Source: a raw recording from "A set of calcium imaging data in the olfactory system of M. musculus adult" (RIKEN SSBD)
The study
The authors use in vivo two-photon calcium imaging at several levels of the adult mouse olfactory system, comparing activity during nasal airflow (natural breathing, artificial sniffing or continuous flow) and during odors at several dilutions.

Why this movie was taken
It is one of a series of short scans of the dorsal olfactory bulb in a living, anesthetized mouse, with no odor listed. The airflow condition and sniff times are unknown. The target is mitral/tufted cell dendrites in glomeruli, with GCaMP3 (brighter when calcium rises). Both panels show the same 509 x 56 µm strip, 0.66 µm per pixel, enlarged 3x. Top: gray fluorescence, fixed contrast, lightly smoothed. Bottom: dF/F against the whole-movie mean (5 µm blur): black no change, red +12%, yellow +32%, white +60% or more, blue -10%, cyan -20%. 120 frames, 0.061 s apart, 0.0 to 7.3 s. Motion and bleaching are not corrected and detector offset is not subtracted, so drift can look like signal. Areas at display white in the gray panel cannot show further brightening there. No structure is labeled.

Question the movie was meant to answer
Does fluorescence in the imaged strip change over time when no odor is listed, and if so, when and where?

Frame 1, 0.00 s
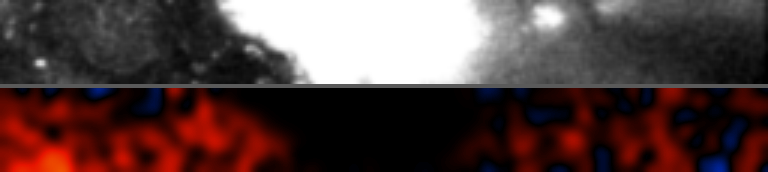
In the dorsal olfactory bulb, sensory axons that express the same odorant receptor converge on a glomerulus, where they excite the apical tufts of mitral and tufted cells by releasing glutamate. Depolarisation and spikes let calcium into these dendrites, and GCaMP3 brightens as it binds that calcium. Periglomerular and short-axon cells shape the response. In other studies, airflow alone can drive this pathway, at least partly because sensory neurons respond to mechanical pressure as well as odor (PMC7378796), so glomeruli can follow breathing without an added odor. This scan asks whether such activity appears here; GCaMP3's slow decay would shrink and smooth rapid sniff-locked signals.

At the start, the dendritic neuropil on the dim, punctate side sits mostly above its movie average, by about 5% overall, with the strongest patch, near 15%, at the strip's edge. A faint rounded area of dendrites in its middle is only about 3% up. The hazier tissue across the bright mass shows a weak mosaic of small rises and dips, much of it probably noise. The early elevation could be raised calcium, but dye bleaching or tissue drift would also make first frames bright, and one frame cannot separate them. The very bright mass between them may be a strongly labelled glomerulus or overfilled tissue; its flat dF/F does not prove silence, since the detector may be saturated there.

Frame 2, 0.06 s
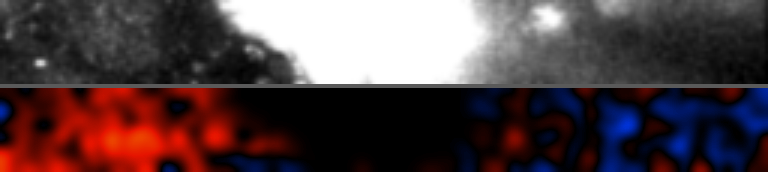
The dim, punctate neuropil stays above its movie average, and the elevation now centres on a faint, rounded area of dendrites, roughly 60 µm wide, that could be a glomerulus. Its mean goes from about 3% to 9%, and nearly every part of it is up. A glomerulus's mitral and tufted tufts share receptor-axon input, so calcium rising across the whole patch would fit common synaptic drive. GCaMP3 can begin to brighten within 61 ms. Averaged over so large a patch, a 6% gain is well beyond photon noise, so a calcium rise or a focus shift is the real choice.

The stronger patch I noted at the strip's edge has already lost nearly half its excess, while the neuropil around the rounded area keeps its mild elevation. The hazy tissue beyond the bright mass slips about 1% below average, mostly at its far end, which is no more than its ordinary flicker. The rise is therefore local, although tissue motion could still produce it. The saturated mass remains uninformative.

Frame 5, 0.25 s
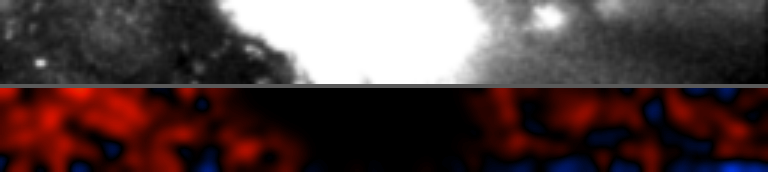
The candidate glomerulus goes through a brief rise, most simply read as calcium entering its mitral and tufted tufts. Fluorescence in its rounded dendritic neuropil peaks at about 13% above average at 0.12 s, with patches near 20%, is still about 10% up at 0.18 s and is down to about 5% by 0.25 s, close to the level of its neighbours. Because the whole rounded outline rises and falls together while the surrounding neuropil stays near 4%, it is more convincing than isolated speckle. It would fit the tufts sharing a short burst of receptor-axon input, perhaps airflow-driven, though no sniff time is available to test that.

The fall takes about 0.12 s and leaves the patch still elevated. In other cells, GCaMP3 fluorescence decays over roughly 0.22 s (PMC4630588), so this fall is quick but possible for calcium; a small focus shift could add to it. The bright spots hold their places, which argues against large sideways motion.

The hazy tissue stays within about 2% of average and patchy, so it shows no matching event.

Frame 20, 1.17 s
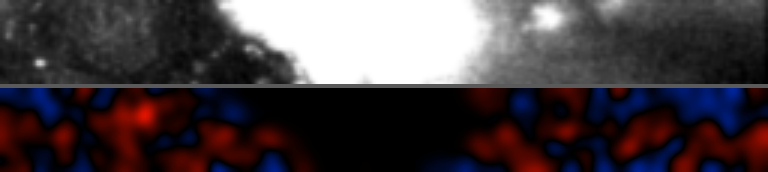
The candidate glomerulus pulses repeatedly, as if its mitral and tufted tufts were receiving successive bursts of receptor-axon input. After the first rise, its neuropil crests again at 0.37 s, about 7% above average, falls to about 5% below by 0.67 s, and crests at 0.80 s (about 4% up) and 1.17 s (2-3% up), with a dip of about 3% below average at 0.98 s. The 0.25 s drop was therefore only the trough between two rises. The crests are roughly 0.25-0.45 s apart, which falls in the range expected for breathing: anesthetized rodents breathe at 2-4 Hz (PMC7378796). The last two are small and patchy, so a rhythm is suggested but not yet established.

Beneath these pulses the dim-side dendrites settle together, with the neighbouring neuropil going from about 5% to 1% above average. Because neighbours share it, this slow decline need not be synaptic; bleaching, drift or gradually falling activity could each cause it. The hazy tissue stays within about 2% of average and shows no pulses, which argues against one field-wide brightness change causing them.

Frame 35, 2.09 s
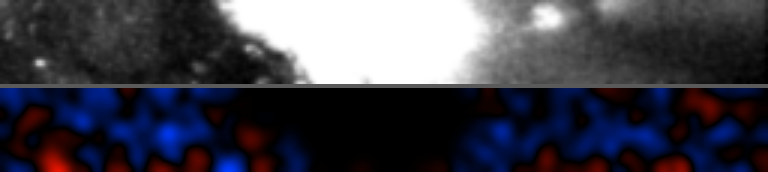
The candidate glomerulus gives two separate rises, which makes a rhythmic drive to its mitral and tufted tufts more likely. Its dendritic neuropil is about 5% below average at 1.29 s, climbs to about 7% above by 1.47 s, sinks back to average by 1.72 s, climbs again to about 7% at 1.84 s and is about 2% below by 2.09 s. Both rises cover nearly the whole rounded outline, and patches within it reach 10-12%.

The crests at 0.80, 1.17, 1.47 and 1.84 s are 0.31-0.37 s apart, about three per second. That fits breathing in an anesthetized mouse, with each breath's airflow bringing a burst of receptor-axon glutamate release. At 1.47 s the surrounding neuropil is flat and the hazy tissue slightly down, which argues against a field-wide brightness change; at 1.84 s the neighbouring dendrites rise too, by about half as much. Each fall takes roughly 0.2 s, which GCaMP3 can follow in part, so the swings need not be noise. A breathing-locked focus shift could have the same rhythm, but the bright spots nearby do not move with it.

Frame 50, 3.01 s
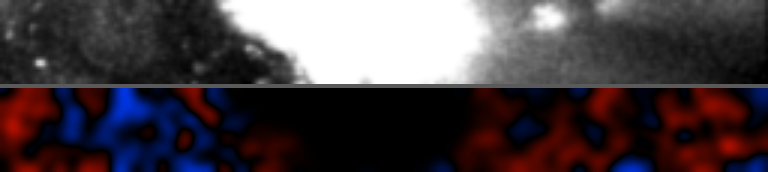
The candidate glomerulus keeps pulsing at about three rises per second, in step with its earlier ones. Its mitral and tufted neuropil crests at 2.15-2.21 s (about 2-3% above average), 2.51-2.58 s (6-7%) and 2.82 s (about 4%), with troughs at 2.39, 2.70 and 3.01 s, when it is about 2% below. The strongest crest covers almost the whole rounded outline. At 2.58 s the neighbouring neuropil and hazy tissue are at or slightly below average, so this peak fits receptor-axon drive shared by the tufts of one glomerulus.

The crests differ in size but not in timing. Photon noise would change both, while breaths that differ in depth, or tufts that respond unequally from breath to breath, would change size alone. GCaMP3 does not have to release all its calcium between breaths; partial decay around a raised level would leave a small ripple like this one. At 2.82 s the neighbouring dendrites rise by about 3% as well, and at 3.01 s the hazy tissue is slightly up while the glomerulus falls, so slight tissue movement may still add to the swings.

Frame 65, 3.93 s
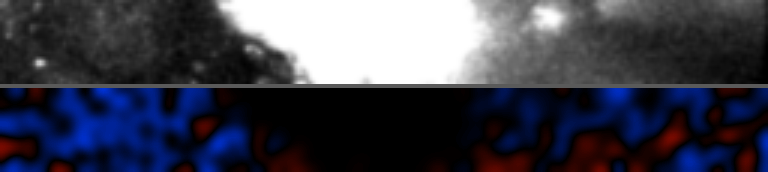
The candidate glomerulus produces two compact rises and a third faint one, continuing the rhythm of about three per second. Its dendritic neuropil goes from about 5% below average at 3.07 s to 5% above at 3.19 s, eases to just under average by 3.43 s, and rises again to 5-6% at 3.49-3.56 s. It is about 4% below at 3.74 s, returns only to average at 3.86 s, and is about 4% below again at 3.93 s. The first rise is nearly confined to the rounded outline; during the second, the neighbouring dendrites are up by about 2%.

Each climb takes one or two frames and each fall about 0.2 s. A fast rise and slower fall is what GCaMP3 would show if bursts of receptor-axon glutamate release drove calcium into shared mitral and tufted tufts and the indicator then decayed. The hazy tissue stays within about 1-2% of average. The low readings at 3.74 and 3.93 s are troughs of the rhythm on a slowly falling level; they do not show inhibition, because the movie mean includes the rises.

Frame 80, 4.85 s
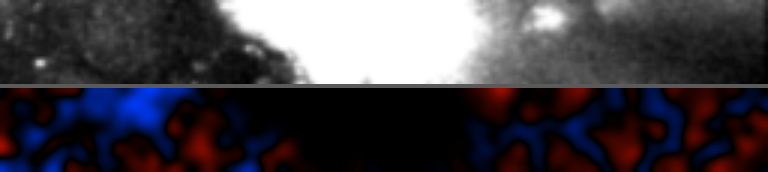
The candidate glomerulus keeps its rhythm, but the pulses now ride on a lower level and crest near the movie average. Its mitral and tufted neuropil stays about 3-4% below average through 4.17 s, rises to about 2% above at 4.23 s, falls to 4% below at 4.36 s, rises to 1-2% above at 4.54 s, and is about 5% down at 4.72-4.78 s and still 3% down at 4.85 s. The two crests are about 0.31 s apart and keep step with the earlier ones. From trough to crest they span about 6%, much like many earlier pulses, so the drive to the tufts probably continues at similar strength.

The crests look patchy because each is small compared with the noise in any one part of the outline. The neighbouring neuropil changes by only 1-2%, and the hazy tissue is slightly up at 4.05 s while the glomerulus is down, so a field-wide brightness change cannot explain the pulses.

The lower level since 3.93 s could reflect less background receptor-axon drive, bleaching or slow focus drift. It does not show inhibition.

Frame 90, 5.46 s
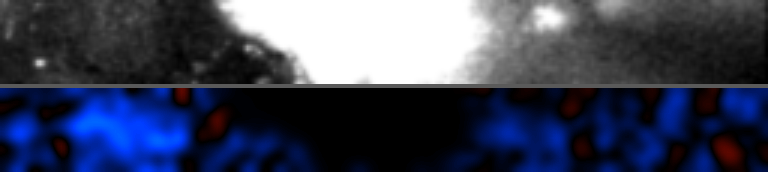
The candidate glomerulus pulses twice and then falls to its lowest level so far. Its mitral and tufted neuropil climbs from about 3% below the movie average at 4.85 s to about 4% above at 4.91 s, when almost the whole rounded outline is up. It drops to 4% below by 5.09 s and crests weakly at 5.21 s, about 1% up. By 5.46 s nearly all of it is down, by about 8%. The crests are about 0.31 s apart and keep the earlier rhythm, so bursts of receptor-axon input probably continue, with breaths of unequal effect.

The deep drop at 5.46 s is the next trough, made larger by a loss that the glomerulus does not bear alone: neighbouring neuropil is about 3% down and the hazy tissue about 2%. Calcium clearing from the tufts can account for the rhythmic part of the fall, while a small focus shift or brightness loss may add to it. An equal fractional loss everywhere would not explain why the glomerulus falls further. Slow drift, bleaching and reduced input all remain possible causes of the lower level, and inhibition is not shown.

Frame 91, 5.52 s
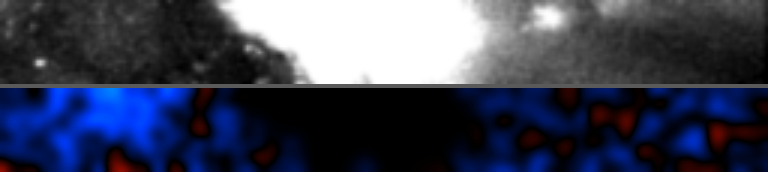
The candidate glomerulus stays low for a second frame, at the bottom of one of its pulses. Its mitral and tufted neuropil averages about 8% below the movie average, with parts down by 10-13%. The deepest part now lies toward the upper edge, while the opposite edge has begun to recover. The scan lines appear to run along the strip and to reach the lower edge up to about 60 ms after the upper one, so a recovery that starts throughout the glomerulus would show there first. The changed pattern may therefore be one shared rise caught partway, with photon noise on top, rather than calcium moving within the tufts.

Low calcium between bursts of receptor-axon drive fits this trough. Neighbouring dendrites are also about 3% down, however, so part of the change is not confined to one glomerulus, and local focus drift remains possible. The hazy tissue is still about 1% low on average, a loss too small to account for the glomerular drop.

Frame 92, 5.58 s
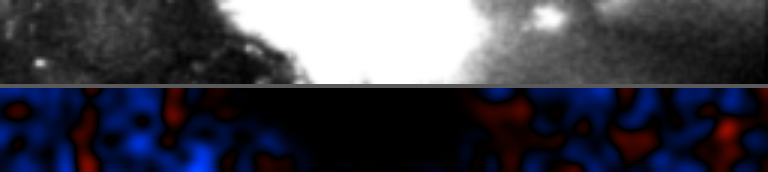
The candidate glomerulus rises out of its trough within one frame, as it has done at earlier upstrokes. Its mitral and tufted neuropil goes from about 8% to about 2% below the movie average, and most of the rounded outline takes part. This rise comes about 0.37 s after the weak crest at 5.21 s, so it keeps the rhythm of roughly three per second and fits another burst of receptor-axon input; GCaMP3 can brighten this fast. The neuropil does not climb above average because the pulse starts from a low level.

The neighbouring dendrites recover too, from about 3% to 2% below average, so a small focus or brightness change may account for a minor part. A single frame cannot show whether the rise has peaked.

The hazy tissue gains weakly beside the bright mass and in a small patch at its far end, while other parts stay down. That mosaic is no larger than its usual flicker, so it shows no coordinated activity there.

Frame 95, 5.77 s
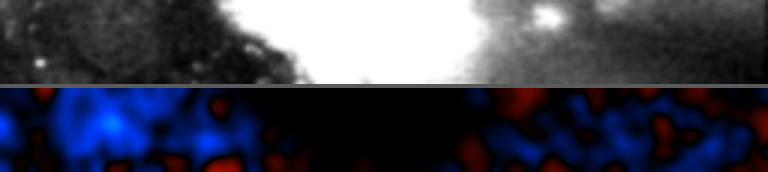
The candidate glomerulus sinks again as a compact unit, completing the fall of its latest weak pulse. Its mitral and tufted neuropil is about 3% below the movie average at 5.64 s, 4% at 5.71 s and 7% at 5.77 s, when almost the whole rounded outline is down, with a core near 13%. The decline spreads over three frames, about 0.2 s, which fits calcium clearing from the tufts and GCaMP3 releasing it between bursts of receptor-axon drive. It follows the 5.46-5.52 s trough by roughly 0.3 s, as the rhythm requires.

The rounded outline and the bright spots stay recognisable and in place, arguing against a large shift. The neuropil around the glomerulus is only about 2% down, and the hazy tissue keeps its usual mosaic, so the loss is mainly local. Two successive troughs near 7-8% below average also show that the level beneath the pulses is now lower than before. Drift, bleaching and reduced input remain unresolved as causes of that slower change.

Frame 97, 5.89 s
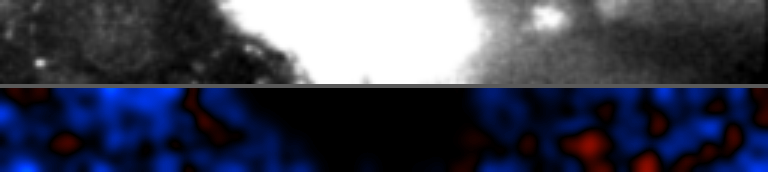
The candidate glomerulus begins to climb out of its trough, though it is still below the movie average. Its mitral and tufted neuropil goes from about 7% down at 5.77 s to 6% at 5.83 s and 4% at 5.89 s. At 5.83 s nearby dendrites are mixed and the hazy tissue beside the bright mass is weakly up, so the low signal is local and not a field-wide brightness loss. Little residual calcium between bursts of receptor-axon input would fit.

By 5.89 s the lower half of the glomerulus has partly recovered to a few percent down while the upper part remains about 7% down. The lower lines are probably scanned up to about 60 ms later, so an upstroke shared by all the tufts would reach them first in each frame; photon noise adds to the unevenness. Surrounding neuropil and much of the hazy tissue are also 1-2% low, a change much smaller than the pulses. Because the average includes the earlier, higher part of the movie, this low level may simply be resting fluorescence; bleaching or focus drift is still possible, and inhibition is not shown.

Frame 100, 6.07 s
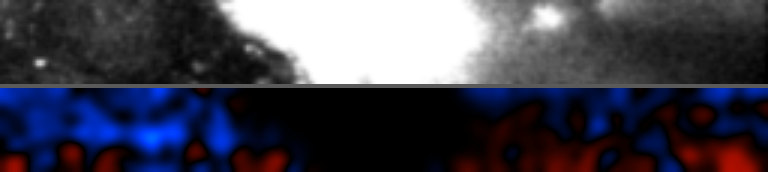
The candidate glomerulus completes another weak pulse. Its mitral and tufted neuropil reaches the movie average at 5.95 s, stays near it at 6.01 s, and is about 4% down at 6.07 s, with a spot near 13%. The crest comes about 0.37 s after the one at 5.58 s, so it keeps the rhythm of roughly three per second. From trough to crest the gain is about 7%, as large as many earlier pulses, although the low level beneath it hides this in any single frame. That fits another burst of receptor-axon input to the shared tufts.

The drop at 6.07 s does not follow the glomerular outline closely. The deepest loss is a band running on into neighbouring dendrites, while neuropil along the strip's lower edge and much of the hazy tissue's lower half are slightly up. With scan lines running along the strip, tissue movement or a brightness change during the frame could produce such banding on top of the pulse's decay; photon noise is the other likely source.

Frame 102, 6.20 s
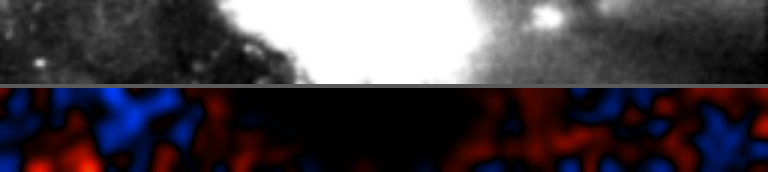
The candidate glomerulus passes through another trough and starts to recover. At 6.13 s its mitral and tufted neuropil averages about 5% below the movie average, with the upper and middle part of the rounded outline down by up to 9%. By 6.20 s the average deficit has halved, although the upper part is still about 5-7% down. Meanwhile the hazy tissue is mostly up by about 1%, which argues against field-wide brightness loss. Low calcium between bursts of receptor-axon drive would fit, but so would local focus drift.

Dendrites along the glomerulus's lower flank are roughly 10-15% above average at 6.20 s. These lines are probably scanned up to about 60 ms after the upper ones, so the early part of a shared upstroke could appear here while the rest of the glomerulus still looks low. The gain is patchy and a single frame, so noise certainly contributes. The trough follows the one at 5.77 s by about 0.36 s, in keeping with the rhythm.

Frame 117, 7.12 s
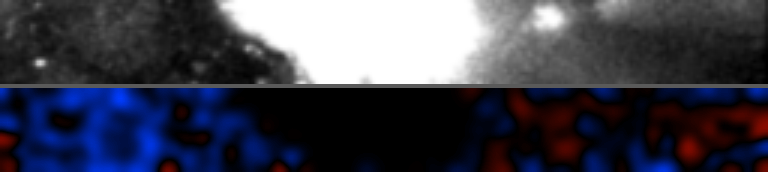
The candidate glomerulus gives its strongest pulse since 3.56 s, followed by two weaker ones. Its mitral and tufted neuropil goes from about 2% below the movie average to 4-5% above at 6.26-6.32 s, when more than nine-tenths of the rounded outline is up and its upper part reaches about 11%. Neighbouring dendrites and the hazy tissue change by no more than about 1%, so this rise is compact and fits a burst of receptor-axon drive to shared tufts. It fades over 6.38-6.44 s.

The next crests come at 6.63-6.69 s, about 2% up, and 6.99 s, still about 1% down, with troughs of 5-6% below average at 6.87 and 7.12 s. Spacing stays near 0.35 s, so the rhythm of about three per second continues. The recovery at 6.26 s argues that the low troughs of the preceding second were not a steady loss of input.

From 6.75 s nearly all the dim-side neuropil is about 2-3% down while the hazy tissue is near average. Such a one-sided loss could mean tilt, local focus drift, bleaching of dimmer dendrites or weaker input; inhibition is not shown.

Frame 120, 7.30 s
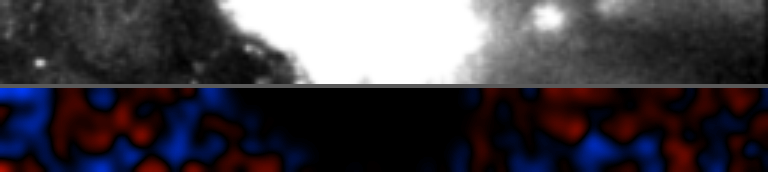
The candidate glomerulus is on the upstroke of another pulse as the scan ends. Its mitral and tufted neuropil is about 5% below the movie average at 7.18 s, 3% at 7.24 s, when its lower part leads, and about 1% above by 7.30 s, with patches up by 4-6% while flanking dendrites stay slightly down. The rise arrives when the rhythm predicts it, about 0.31 s after the 6.99 s crest, so renewed receptor-axon input is likely. The return toward average cannot settle whether bleaching lowered the recent level, because a pulse on a bleached baseline would look the same.

Overall, the glomerulus pulses about 2.9 times per second throughout, with a rise of roughly 0.11 s and a fall of about 0.23 s on average. The bright spots, the bright mass's edge and the hazy tissue show no matching rhythm, so a breathing-locked focus shift is not favoured, though not excluded. The rate fits the 2-4 Hz breathing of anesthetized rodents (PMC7378796). Airflow-driven synaptic activity without an added odor is therefore the likeliest reading, but no sniff record confirms it.

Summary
Sensory axons sharing one odorant receptor excite the mitral and tufted tufts of a glomerulus with glutamate. Calcium then enters these dendrites and GCaMP3 brightens. In other studies, the rhythmic movement of air alone can provide this drive, and anesthetized rodents breathe at 2-4 Hz (PMC7378796).

Here, a faint rounded area of dendrites about 60 µm wide, probably a glomerulus, pulsed about 2.9 times per second for the whole scan. Its mean swung by roughly 7% from trough to crest in a typical cycle, with a rise of about 0.11 s and a fall of about 0.23 s. The largest pulse, 13% above the movie average, came at 0.12 s; others reached 5-7% near 1.47, 1.84, 2.51, 3.19, 3.56 and 6.32 s. Many weaker crests between them kept the same timing. GCaMP3 fluorescence decays over about 0.22 s in other cells (PMC4630588), so it can follow part of such a rhythm.

Beneath the pulses, the dim-side dendrites drifted down by about 4-5%, shared by the glomerulus and its neighbours. Bleaching, focus drift or falling activity could each cause that, and inhibition was not shown. The hazy tissue flickered without a clear response, and the very bright mass was unreadable where saturated.

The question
Yes: fluorescence changes without a listed odor, mainly in one glomerulus-shaped patch. There it rises and falls about every 0.34 s, from the first pulse at 0.12 s to the upstroke at 7.30 s, with stable timing and variable size. Deepest troughs are at 5.46-5.52 and 5.77 s. Dendrites between this patch and the bright mass carry a weaker version, about a third as strong; the hazy tissue carries none that stands out from noise. The bright spots and the edge of the bright mass do not move or change contrast with the rhythm, which argues against tissue movement as the cause. Two other scans of the series with no listed odor show similar glomerular rhythms, at about 2.7-2.9 Hz. Breathing-locked synaptic activity is the likeliest explanation. It is not proven, because no sniff times were recorded here, the airflow condition is unknown and axial movement cannot be excluded. Saturation prevents any verdict on much of the bright mass.

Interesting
1. The candidate glomerulus pulses as a unit at a breathing-like rate. This could reflect receptor neurons that sense airflow, or odor traces in room air. Confidence is high for the rhythm, moderate for a synaptic cause and low for choosing between pressure and odor. Recorded airflow, a naris block, filtered air and a calcium-insensitive reference dye would separate these. If the nose was under continuous flow, the breathing explanation would be weakened.

2. The bright mass, over 100 µm across, is far brighter than the adjoining neuropil, and its dF/F is almost perfectly flat, as clipped detector values would be. It could contain strongly labelled or tonically active dendrites, or overfilled, unhealthy tissue. The contrast is certain but its cause is not; lower-gain scans, a depth stack and a weak odor test would show whether it responds.

3. A compact bright body, roughly 20 µm across, stays in place in the hazy tissue. Its size fits a tufted cell body. Its dF/F varies by only about 1% and shows no clear breathing-rate rhythm, so it is either silent at this rate or too filled with indicator to report calcium. Confidence is low; a depth stack tracing its dendrite, a check for nuclear filling and odor imaging would test this.

